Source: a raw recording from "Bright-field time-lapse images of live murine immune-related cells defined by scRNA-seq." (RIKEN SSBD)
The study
Single live mouse cells were filmed, then isolated by an automated cell picker and profiled by single-cell RNA sequencing, which gave each cell its type. One set covers three cell lines (T cell, leukemia, hematopoietic progenitor); the other covers primary blood CD4+ T, CD8+ T and B cells.

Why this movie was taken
It is one of many recordings in a collection pairing live images with sequencing-defined cell types; it was not chosen for any event and may be uneventful. It shows one cell typed as the leukemia line, from the three lines apparently imaged as a mixture (inferred from the file name). Greyscale bright field, 20x objective, one focal plane; brightness is optical contrast and depends on focus, with no reporter. 30 frames, 1 min apart, 0 to 29 min. The field is a 32 x 32 µm crop, enlarged 4x to 0.08 µm per pixel, with fixed contrast and no frames dropped or averaged. The crop appears re-centred on the cell in each frame (inferred), so travel across the dish cannot be read. No treatment or control is recorded; medium, temperature and substrate are unknown.

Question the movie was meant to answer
What do the outline, shape and internal texture of this cell look like over 29 min, and do they change?

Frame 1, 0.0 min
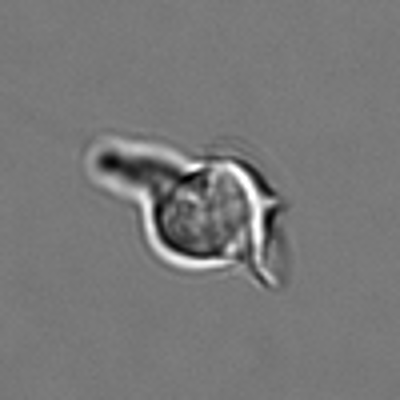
The system is a single mouse leukemia-line cell, a blood-lineage cell with a thin cytoplasm around a large nucleus. Beneath its membrane lies an actin-myosin cortex. In white cells generally, Rac-driven actin polymerisation pushes out thin sheets and ruffles at the front, while RhoA/ROCK-driven myosin contraction works near the rear stalk, the uropod (PMC7073024). The recording asks how far this living shape and internal texture vary over half an hour, so that appearance can be set beside the cell's sequencing-defined identity.

At the start the cell is already strongly polarised rather than round. Its body, about 9 µm across, extends a blunt stalk roughly 6 µm long and carries a thin, pointed veil with a spike on the opposite side. A very faint line runs outward from the stalk tip, away from the body, perhaps a retraction fibre. The veil is probably an actin-rich lamella or ruffle and the stalk probably a uropod, which would make the veiled side the front. A single frame shows no movement, so a stalk that is instead a leading pseudopod, or a small attached neighbour, remains possible. The smooth, sharply bounded body and mottled interior suggest an intact membrane, with the mottling probably from nucleus and organelles. No condensed chromosomes or cleavage furrow are evident, so nothing indicates division.

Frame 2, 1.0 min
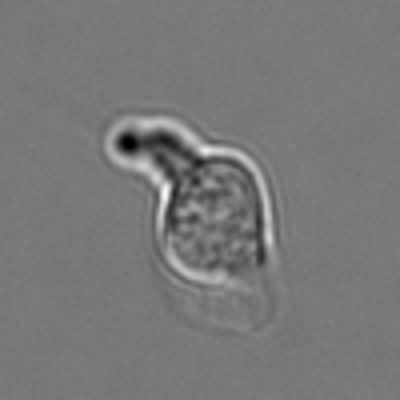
The cell has rebuilt its front within a minute. The narrow, upright veil and its spike are gone, and a thin, almost transparent sheet about 8 µm wide now reaches roughly 4 µm beyond the body, on the side away from the stalk. Such a sheet, too thin to hold the nucleus or most organelles, is probably a lamella driven by branched actin polymerisation. The earlier veil was probably a folded ruffle that either flattened or was withdrawn and replaced; one-minute sampling cannot separate these.

The body has lengthened from round to about 8 by 10 µm along the axis from stalk to sheet, as expected if front protrusion and rear contraction act together. The stalk has bent and stayed, its neck opening into the body, which favours a uropod over an attached neighbour. The interior looks more evenly granular, perhaps because the body flattened or organelles shifted, though focus could contribute.

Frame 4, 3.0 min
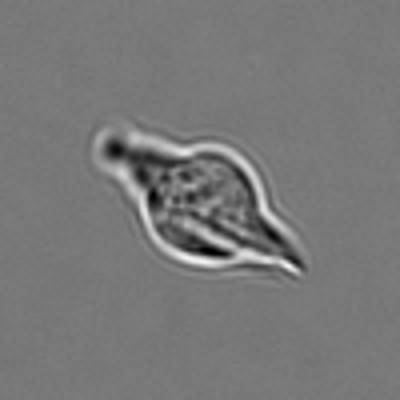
The cell has jumped about 7 µm within a minute and its broad front sheet has become a narrow, pointed protrusion. By 2 min the body had rounded to about 9 µm, barely moving, and the sheet was shorter and creased by a ridge. By 3 min, judged against the fixed background texture, body and stalk have shifted together, and the sheet is replaced by a sharp tip, some 40° from its former direction, reaching 4-5 µm beyond the body. Straight ridges run from the tip back across the body. They are probably folds of membrane and cortex, formed as a poorly anchored lamella lifted and swept together. A tip stuck to the dish and pulled taut is less likely, because it lies well beyond ground the sheet had reached. The cause of the jump is not visible; fast crawling, lost front adhesion or fluid motion could each produce it. The veil at the start may have been an earlier fold of this kind.

The stalk persists, its neck now tapering smoothly into the body, further support for one continuous cell. The faint line from its tip has swung by about 10°, as expected of a strand still held at its far end while the cell moved. Dark granules lie mainly on the stalk side, perhaps organelles kept behind the nucleus.

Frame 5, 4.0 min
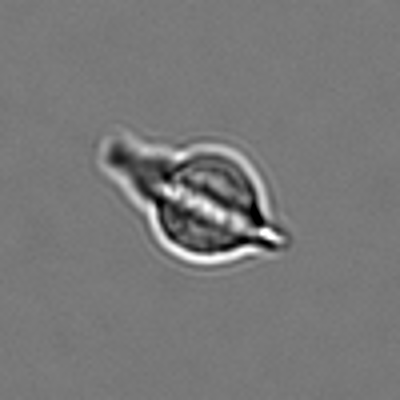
The cell has been carried a further 13 µm within a minute and has rounded up, while its surface folds have resolved into one ridge along the polarity axis. The pointed protrusion has shortened to a 2 µm stub. The tapered shoulders behind it are gone, leaving a nearly circular body about 9 µm across. Protrusion tip, body and stalk all moved together against the fixed background, so the front is not stuck to the dish. So large a step with the lamella folded away suggests passive displacement of a loosened cell, perhaps by fluid motion, more than crawling; nothing in the movie reports the cause.

The beaded ridge, about 1 µm wide, runs unbroken from the stub across the body to the stalk base. Its continuity with the protrusion favours a fold of lamella standing on the upper surface, seen edge-on, over a nuclear cleft. A cytoskeletal bundle, or the cell rolling about its long axis, remains possible. The outline is not pinched at the ridge, so this is not a cleavage furrow.

The stalk remains about 6 µm long, so the rear is outlasting successive front shapes. The faint line behind it is barely detectable, perhaps stretched thinner or out of focus. The dark granules are no longer distinct, perhaps hidden by the fold or a focus shift.

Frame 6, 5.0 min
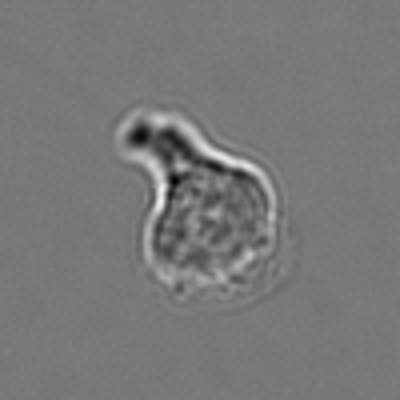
The cell has swung about 12 µm back toward its earlier place and spread its front again, undoing the displacement and rounding of the last minutes. It settles about 9 µm ahead of where it lay at 2 min, on the side away from the stalk. A return this fast, toward the side where the trailing line runs, fits elastic recoil on a rear tether, though reversed fluid motion would look the same. In neutrophils under flow, membrane tethers some 20 µm long can form and retract (PMC8230032). The line is clear again behind the stalk tip.

The narrow stub is gone, and a faint, broad sheet about 11 µm wide rims the side away from the stalk, reaching roughly 2 µm past the granular body. Renewed branched actin assembly probably drives it, once the front could hold to the dish again. The body's sharp edge fades along that side but stays crisp elsewhere, as expected where cytoplasm thins into a lamella.

The ridge vanished within the same minute, leaving an evenly mottled interior. That argues against a nuclear cleft or stable bundle and supports a transient fold that flattened or was resorbed. A cell rolling to show its sheet face-on instead of edge-on would look similar.

The stalk, still about 6 µm long, now bends against the body, and the stalk-to-front axis has turned by roughly 35°.

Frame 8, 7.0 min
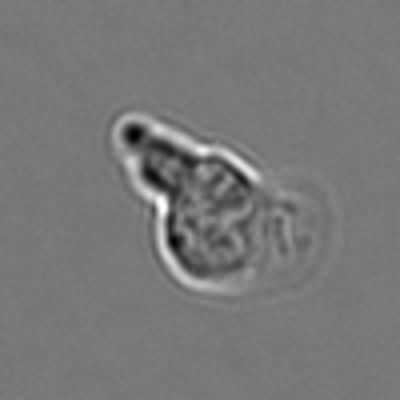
The cell has taken its front through another cycle of collapse and regrowth. At 6 min the faint sheet had gone, leaving several short projections, the longest about 2 µm. A minute later a broad, thin sheet reaches roughly 5-6 µm beyond the body, the farthest so far. Actin assembly probably stalled, letting the sheet ruffle or retract, then restarted across the front. Several separate projections at 6 min are hard to explain as one sheet turning edge-on, which weakens the rolling alternative. Short ridges at the new sheet's base are probably ruffles or uneven thickness.

The front has also shifted by some 50° around the body from its position at 5 min, so the cell probably re-steers as it rebuilds the lamella. The stalk has straightened, and its base has broadened to about 5 µm, tapering to a dense tip. Cytoplasm probably moves between body and stalk, consistent with a uropod. The body's interior now shows coarser, winding contours, perhaps nuclear lobes or surface folds, though focus could contribute.

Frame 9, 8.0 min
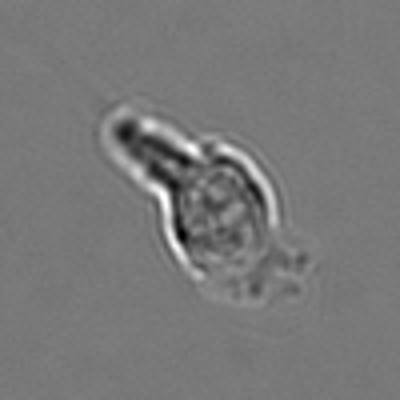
The cell has swung its front back into line with its rear. The flank that carried part of the sheet at 7 min now has a crisp, rounded edge, and thin cytoplasm extends instead about 4-5 µm from the pole nearly opposite the stalk, some 40° from its former direction. Actin assembly has probably declined along that flank and concentrated at the new pole, though the existing sheet sliding around would look the same.

The new front is less smooth, with several dark spots up to about 1 µm across. They may be small ruffles, adhesions, or vesicles pushed into the lamella; bright field cannot separate these.

The stalk has lost its broad base and become slimmer, nearly parallel-sided and about 7 µm long, while the body has narrowed to about 8 µm. Rear contraction probably moved some stalk cytoplasm forward, as expected of a uropod. A small notch or bleb marks one side of the stalk-body junction. The body's coarse winding contours have softened, favouring changeable surface folds over fixed nuclear lobes.

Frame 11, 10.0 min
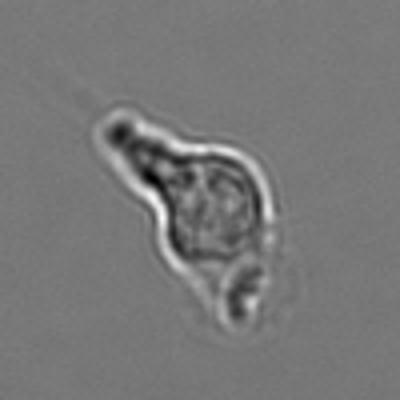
The cell has rebuilt its front twice more, ending with a thicker protrusion, and has begun to move forward. At 9 min the body had rounded to about 8.5 µm, and a faint, speckled sheet reached about 3 µm from one flank. By 10 min the main protrusion had shifted some 60° to the other side of the stalk axis, as a dense lobe about 6 by 3 µm joined to the body by thin, web-like cytoplasm. The lobe is probably a gathered ruffle or a cytoplasm-filled pseudopod. The front thus wanders around the axis while the rear keeps its form, probably because actin assembly keeps moving between competing sites.

Against the fixed background the body stayed within about 1 µm from 8 to 9 min, then advanced about 3 µm, with the stalk tip following. The stalk therefore trails, as a uropod should.

The larger dark spots seen at 8 min did not persist, which argues against long-lived adhesions, and the notch at the stalk base was transient.

The stalk has become tapered, with a dense tip. The faint line still trails outward from that tip and points back toward where the tip lay at the start, consistent with a retraction fibre.

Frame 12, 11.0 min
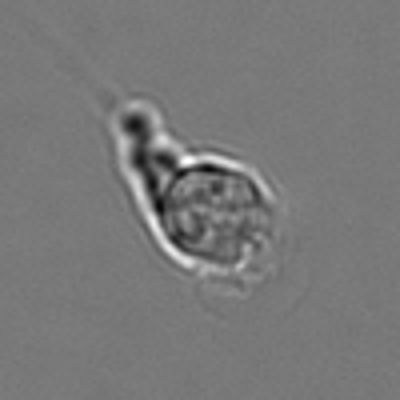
The cell has stepped about 7 µm forward within a minute and spread its front back into a thin lamella, in line with its rear. Body and stalk tip moved equally against the fixed background, toward the lamella and away from the stalk, so the rear was carried along instead of being stretched. Such a step fits release of rear adhesion under contraction, although passive displacement as at 3-5 min is not excluded.

The dense lobe is gone, and a very faint, rounded sheet about 9 µm wide now reaches roughly 4 µm beyond the body, nearly opposite the stalk. The lobe was therefore more likely a gathered ruffle that flattened than a thick pseudopod, though withdrawal followed by fresh actin assembly would look the same. Short creases at the sheet's base may be remnants of the fold.

A sharp, curved boundary now separates the rounded, mottled body from the stalk, whose dense cytoplasm runs forward along one flank. This boundary is probably the rear of the large nucleus, with organelles and cytoplasm packed behind it, although focus could have sharpened it. The stalk has bent and developed a knobbed tip.

The faint trailing line can be followed at least 8 µm from the tip, and it lies along the path the tip has just travelled. This strongly favours a retraction fibre or membrane tether left by an adhering uropod.

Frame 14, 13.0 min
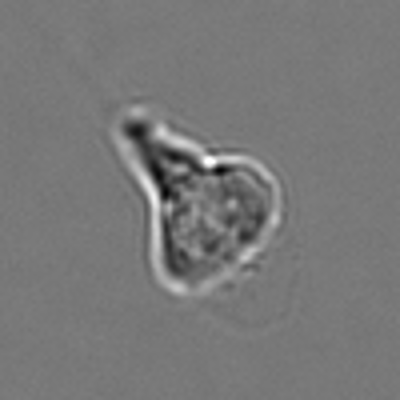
The cell has swung its front to one side and back, with the body bending about the rear stalk as it went. By 12 min a thin sheet, probably a lamella, reached about 4 µm beyond the granular body, some 50-60° from its 11 min direction, and the body had stretched to about 11 µm behind it. A minute later that flank was rounded and sharply edged, and a faint sheet again lay near the old direction. Actin assembly probably shifted between competing front sites, though one-minute sampling cannot exclude one sheet sliding around. The cell gained no ground in these two minutes, body and stalk tip shifting only about 1 µm per minute, so changing the front's direction did not by itself move it.

The notch at the stalk-body junction changed sides between 12 and 13 min, so it is probably a bend rather than a fixed constriction. The stalk then widened to a wedge, as if rear cytoplasm were joining the body.

The sharp internal boundary seen at 11 min was gone by 12 min, which weakens its reading as the nuclear edge, though focus may hide it. The trailing line is weak at 12 min but distinct again at 13 min in the same place, so it stays attached and its strength probably varies with focus.

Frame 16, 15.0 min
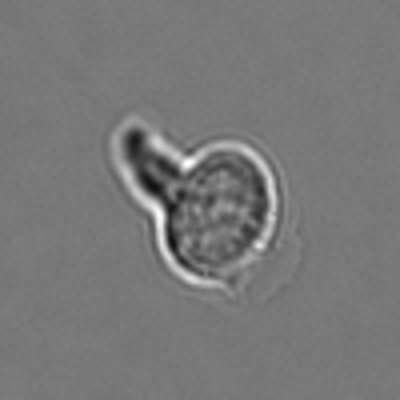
The cell has kept its front in line with the rear stalk for two minutes, while rounding its body and reworking the lamella in place. By 14 min the wedge-shaped body was nearly circular, about 9 µm across, and the faint sheet had become creased and granular. By 15 min the sheet is smooth again, reaching about 3 µm beyond the body, with a small pointed fold at one margin. Its direction shifts by only about 20°, so actin assembly probably continued at one site while the sheet ruffled and flattened.

The stalk's wedge-shaped base has narrowed to a distinct neck, leaving a blunt, roughly parallel-sided stalk about 5-6 µm long. Cortical contraction probably pushed cytoplasm from this base into the body, as the broad base seen at 13 min did not persist.

A rounded inner boundary reappears on the stalk side at 14 min, and by 15 min a contour follows much of the body edge. This partly restores the nuclear-edge reading, though diffraction from the rounded body could produce similar contours.

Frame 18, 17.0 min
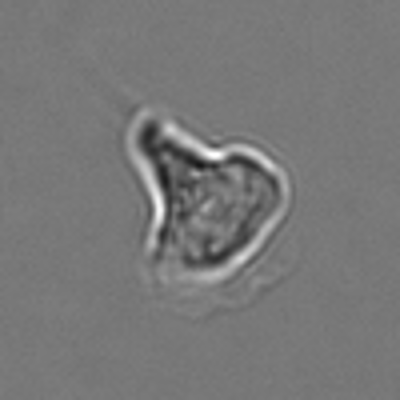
The cell has moved forward about 2.5-3 µm, widened its front and turned it toward one flank, then reshaped its body from a ball on a stalk into a wedge. The advance came by 16 min, with the stalk tip following the body, as a smooth sheet, probably a lamella, arched around about 10 µm of the front with a dense fold at its base. A minute later the cell has hardly moved, the fold is gone, the sheet's margin is wrinkled, and its centre has turned by roughly 20-40°. Actin assembly probably spread along the front from the existing site.

The stalk's neck has opened into the body, leaving a short tip. One flank now runs in a concave line from that tip to the front corner, as expected of cortex under tension between two anchored points.

A rounded boundary about 7 µm across crossed the stalk base at 16 min, separate from a bulging flank. This favours a nuclear edge over simple edge diffraction, though it is lost in the wedge through deformation or defocus.

The trailing line can be detected in both frames, along the ground the stalk tip crossed earlier. It is therefore probably one lasting fibre that dims with focus.

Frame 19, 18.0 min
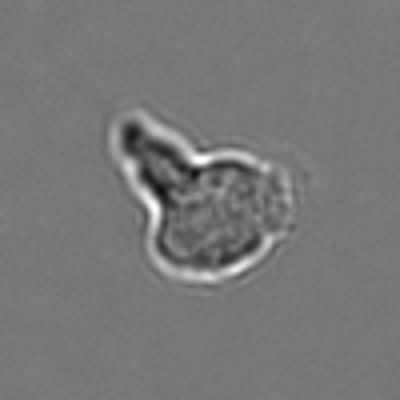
The cell has abandoned one front and opened another about 90-100° away, across the stalk axis. The wrinkled sheet is gone and its flank is rounded and sharply edged, while a speckled protrusion about 6 µm wide now breaks the formerly crisp opposite flank, reaching roughly 2 µm beyond it. Actin assembly probably collapsed at the old site and restarted at the new one. A jump this wide within a minute fits competing sites better than one sliding sheet, though sampling cannot exclude rapid sliding. The speckles may be small ruffles or granular cytoplasm entering the front, and make a smooth, freshly formed bleb less likely.

The wedge has reverted to a rounded body with a distinct stalk about 6 µm long. The taut, concave flank lost its front corner as the sheet disappeared, supporting tension between rear and front that was then released. Dense cytoplasm lines the regained stalk, so the uropod probably re-formed by contraction at its neck. Its tip moved less than 1 µm, so the rear held its place through the switch of front. The trailing line is fainter but still present along the same path, so it has not detached.

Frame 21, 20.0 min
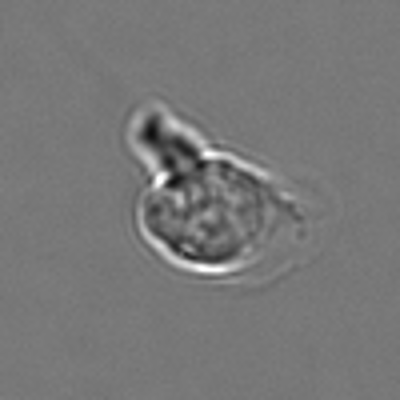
The cell has swung its front across the stalk axis and back, finishing with a much larger lamella. By 19 min the speckled protrusion was gone, its flank had become smooth and sharply edged, and a small, thin sheet lay nearly 100° around the body. A minute later that site had closed, and a smooth sheet reached about 5 µm beyond the body, back toward the earlier side. The front seen at 18 min was thus brief, which fits actin assembly alternating between competing sites. The granular body ends in a rounded edge behind the clear sheet, as expected if nucleus and organelles are kept out of a thin lamella. Despite the larger lamella the body shifted only 1-2 µm and the stalk tip about 1 µm per minute, so protrusion is not being turned into much travel.

A dark fold marks one margin of the sheet and continues a nearly straight flank from the stalk neck, probably cortex pulled taut between rear and front, as at 17 min. The opposite flank bulges beside the shortened stalk, making a sharp notch. Granules fill this bulge, favouring displaced cytoplasm over a fresh bleb. The faint trailing line has strengthened at the stalk tip without changing position, supporting a persistent retraction fibre whose contrast varies with focus.

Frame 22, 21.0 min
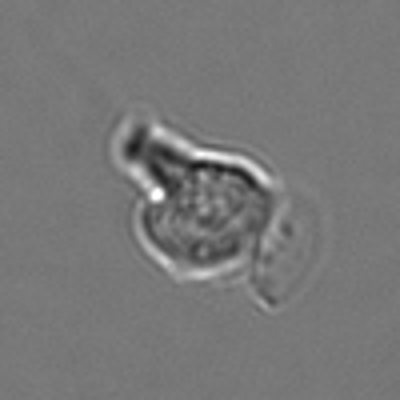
The cell has kept its front in place for a minute while reshaping the lamella's edges. A thin, clear sheet still reaches about 4-5 µm beyond the body in nearly the same direction, now about 10 µm wide, so actin assembly probably persisted at this site instead of jumping to a rival one. Dark spots inside the sheet and a line along its base are probably small ruffles or creases, though granules entering from the body could look similar.

The fold along one margin is gone, and the opposite margin now ends in a sharp, dark corner projecting past the body flank. That corner is probably a new fold or a locally anchored edge. The flank that ran straight into the old fold now bulges outward, as expected if tension there was released when the fold was lost.

The stalk has swung roughly 15-20°, bringing it closer to line with the front. Its neck merges smoothly into one flank but keeps the notch on the other, so cytoplasm is probably continuous across it.

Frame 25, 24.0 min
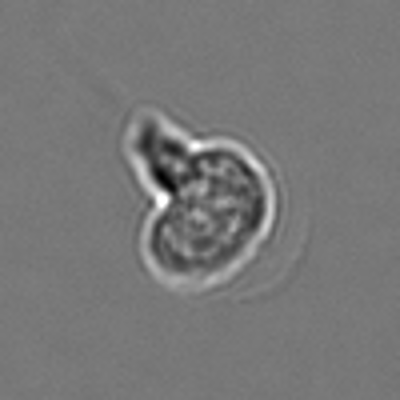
The cell has taken its front through another round of spreading, gathering and re-spreading, while its rear reversibly gave up and regained its shape. At 22 min the lamella was creased and had swung some 45° around a rounded body. By 23 min it was replaced, back across the axis, by two parallel ridges about 4 µm long. These are probably folds or gathered edges of the sheet, though stiff, finger-like protrusions are possible. Now a smooth, very faint sheet reaches about 3 µm beyond the body, nearly opposite the stalk, so actin assembly has probably resumed along a broad front.

The stalk's neck opened into the body at 23 min, leaving a short, dense tip, then narrowed again into a stalk about 6 µm long, notched on both sides. This repeats the 17-18 min sequence and supports cytoplasm passing through a contractile uropod neck. The body has widened across the axis to about 11 µm, perhaps spreading behind the lamella. The trailing line, traceable in successive minutes, strengthens the case for a retraction fibre.

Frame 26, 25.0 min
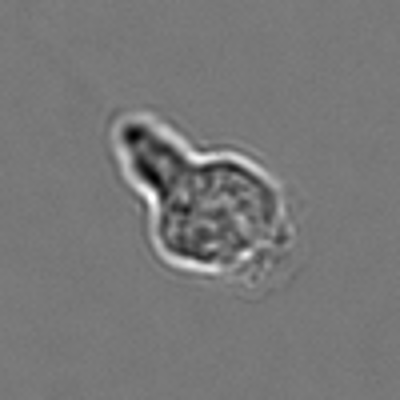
The cell has kept its front opposite the rear stalk while its lamella has become rough, and its body has narrowed along that axis. The smooth sheet of a minute ago now carries several dark spots up to about 1 µm across at its base, with a faint clear margin still reaching roughly 3 µm beyond the body. Because the front's direction shifted by only about 10°, actin assembly probably continued at this site while the sheet buckled into small ruffles. Granules or vesicles moving from the body into the lamella could look similar, especially as the body's crisp edge has become broken and irregular only there.

The body has shrunk from about 11 to 9-10 µm across the axis, so the earlier widening was brief. The stalk has swung into line with the front, and its deep notches have opened into shallow shoulders. This suggests tension between front and rear, perhaps with cortical contraction, drawing the cell into one straight, polarised axis.

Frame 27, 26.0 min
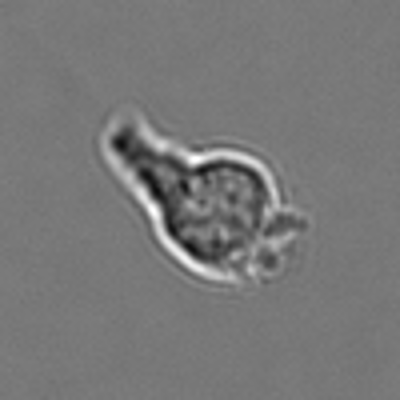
The cell has gathered its rough lamella into two separate, dense projections, while front and rear stay in line. One is a pointed lobe about 3.5 by 1.5 µm and the other a rounder knob about 2 µm across, with only traces of thin sheet around them. The dark spots of a minute ago probably were ruffles that grew and merged as the sheet lifted or collapsed. Granular cytoplasm entering small pseudopods would look similar.

Front and stalk have both turned by roughly 10-15° in the same sense, so the cell probably pivoted as a unit instead of choosing a new front site.

The stalk's base has widened into the body. One flank now runs almost unbroken from stalk to front corner, while the other keeps its notch. As at 17 and 20 min, this suggests cortex pulled taut along one side. The stalk's end is blurred, perhaps because it has lifted from the focal plane, so its length is uncertain.

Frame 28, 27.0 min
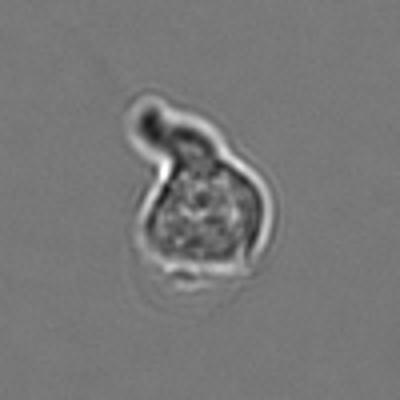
The cell has swapped its two dense front projections for a broad, thin lamella and swung its body toward the flank that had looked taut. A very faint rounded sheet, about 9-10 µm wide, now reaches roughly 4 µm beyond the body, some 70-80° from the projections' former direction. Their old site has become smooth, sharply edged flank. Actin assembly probably faded there and spread along a new front, though the projections could have swept sideways and flattened. A short fold at the sheet's base and a crease at one corner may be remnants of ruffling.

The granular body ends in a nearly straight edge behind the clear sheet, again suggesting that nucleus and organelles are kept out of it.

Against the fixed background the body moved almost 4 µm sideways while the stalk tip moved less than 1 µm. The body therefore pivoted about a rear that held its place, which supports an adhering uropod. The stalk axis turned by 20-25° and kinked between its base and dense tip. The deep notch has changed sides, as at 12-13 min, which supports bending over a fixed constriction. The tip is again well defined and the stalk about 6 µm long, so its blurred end at 26 min was probably temporary lift or defocus.

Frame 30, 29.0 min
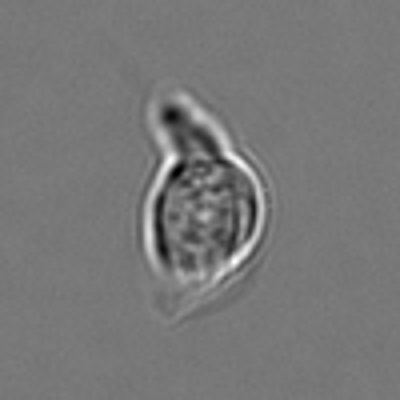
The cell has spread its front to one flank, then gathered it into a point closer to the old direction. By 28 min the body had rounded to about 9 µm, with a broad, speckled sheet reaching about 3 µm beyond it, some 50° from its 27 min direction. Now a pointed protrusion extends about 4 µm, some 50-60° back. A ridge runs from its tip along the flank, with a faint rim of sheet outside. That rim suggests the lamella was folding inward rather than replaced, though new actin assembly at the tip remains possible.

The stalk lost its kink, further evidence that it bends flexibly. A rounded boundary crossed its base at 28 min, and an inner contour now lies about 1 µm inside one flank; either could be the nuclear edge, but a fold could also make the latter.

Over 29 min, the front and surface texture changed repeatedly, whereas the stalk and its trailing line persisted. Measured against the fixed background, the body has ended about 24 µm and the stalk tip about 23 µm from their starting places, away from the stalk side. Nearly all of this was gained by 16 min; the tip has since stayed within about 3 µm. No division appeared. This fits a migrating cell with a stable, uropod-like rear and an unstable front that is now held nearly in place; how much of the early travel was active remains unproven.

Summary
This mouse leukemia-line cell behaves as a polarised amoeboid cell, with a restless front and a durable rear. At 0 min its round body, about 9 µm across, already carried a folded veil opposite a stalk about 6 µm long, with a faint line trailing from the stalk. The front then cycled through broad, thin sheets (1, 5, 7, 11, 20 and 27 min) and gathered forms: points, ridges or lobes (3, 10, 23, 26 and 29 min). The sheets are probably lamellae built by branched actin assembly, and the gathered forms probably ruffles or folds. The front often turned by 40-100° within a minute (for example 17-18 min), probably as actin assembly shifted between competing sites, but stayed on the half of the cell away from the stalk.

The static background texture lets travel be recovered, assuming the stage held still. The cell was displaced about 7 and then 13 µm from 2 to 4 min, with its lamella folded, and swung 12 µm back by 5 min. It stepped 3 and 7 µm forward at 10 and 11 min and about 2.5 µm at 16 min. It ended about 24 µm from its start, stalk trailing, though the stalk tip gained under 2 µm net after 16 min. The early excursion looks passive; its cause is not visible.

The stalk was probably a contractile uropod. It bent, kinked and opened into the body (17 and 23 min), then regained its neck within a minute. No division or loss of membrane integrity appeared. No molecule was labelled, so the roles of actin and myosin are inferred from other white cells.

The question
The movie answers the descriptive question clearly for outline and shape, but only partly for internal texture. The cell keeps one plan throughout: a rounded, granular body of roughly 8-11 µm, a dense stalk and a thin front (0, 7, 15, 21 and 29 min). Within that plan, the outline changes almost every minute, mostly at the front. The interior ranges from even mottling (5 min) to winding contours (7 min), a ridge (4 min) and inner boundaries (11, 15 and 29 min). A single focal plane cannot separate nucleus, surface folds and defocus. Two other cells of this line share the stalk-and-ruffle plan, and one T-line cell stayed stalkless, but so few cells cannot show whether the plan distinguishes the lines.

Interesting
1. The rear persists while the front wanders, which could mean that a stable rear organiser preserves polarity without a fixed front. In leukocytes, ERM proteins and RhoA/ROCK at the uropod are thought to prevent pseudopods elsewhere than the front (PMC7073024). The observation is firm; the uropod identity is likely, since the stalk trails. Imaging labelled F-actin, myosin II and ezrin, with and without ROCK inhibition, in an uncropped field would test this.

2. The line trailing from the stalk tip stays in place relative to the background from 11 to 28 min and lies along ground the tip had crossed. It turned as the cell was displaced at 3-4 min, and at 26-27 min the body pivoted about a nearly still tip. A rear retraction fibre or tether could both anchor the cell and pull it back. The fixed position is well supported, but the tethering role only moderately. Cutting the line with a laser, or integrin blockade with interference reflection microscopy, would test it.

3. Straight flanks between stalk and front corner (17, 20 and 26 min) were followed by rounding or bulging after front folds disappeared (18 and 21 min). Cortical tension may link front and rear and limit competing protrusions; in neutrophils, membrane tension does restrain secondary fronts (PMC4900667). Confidence here is low to moderate. Laser-cutting the flank cortex or measuring membrane tension during local Rac activation would test it.

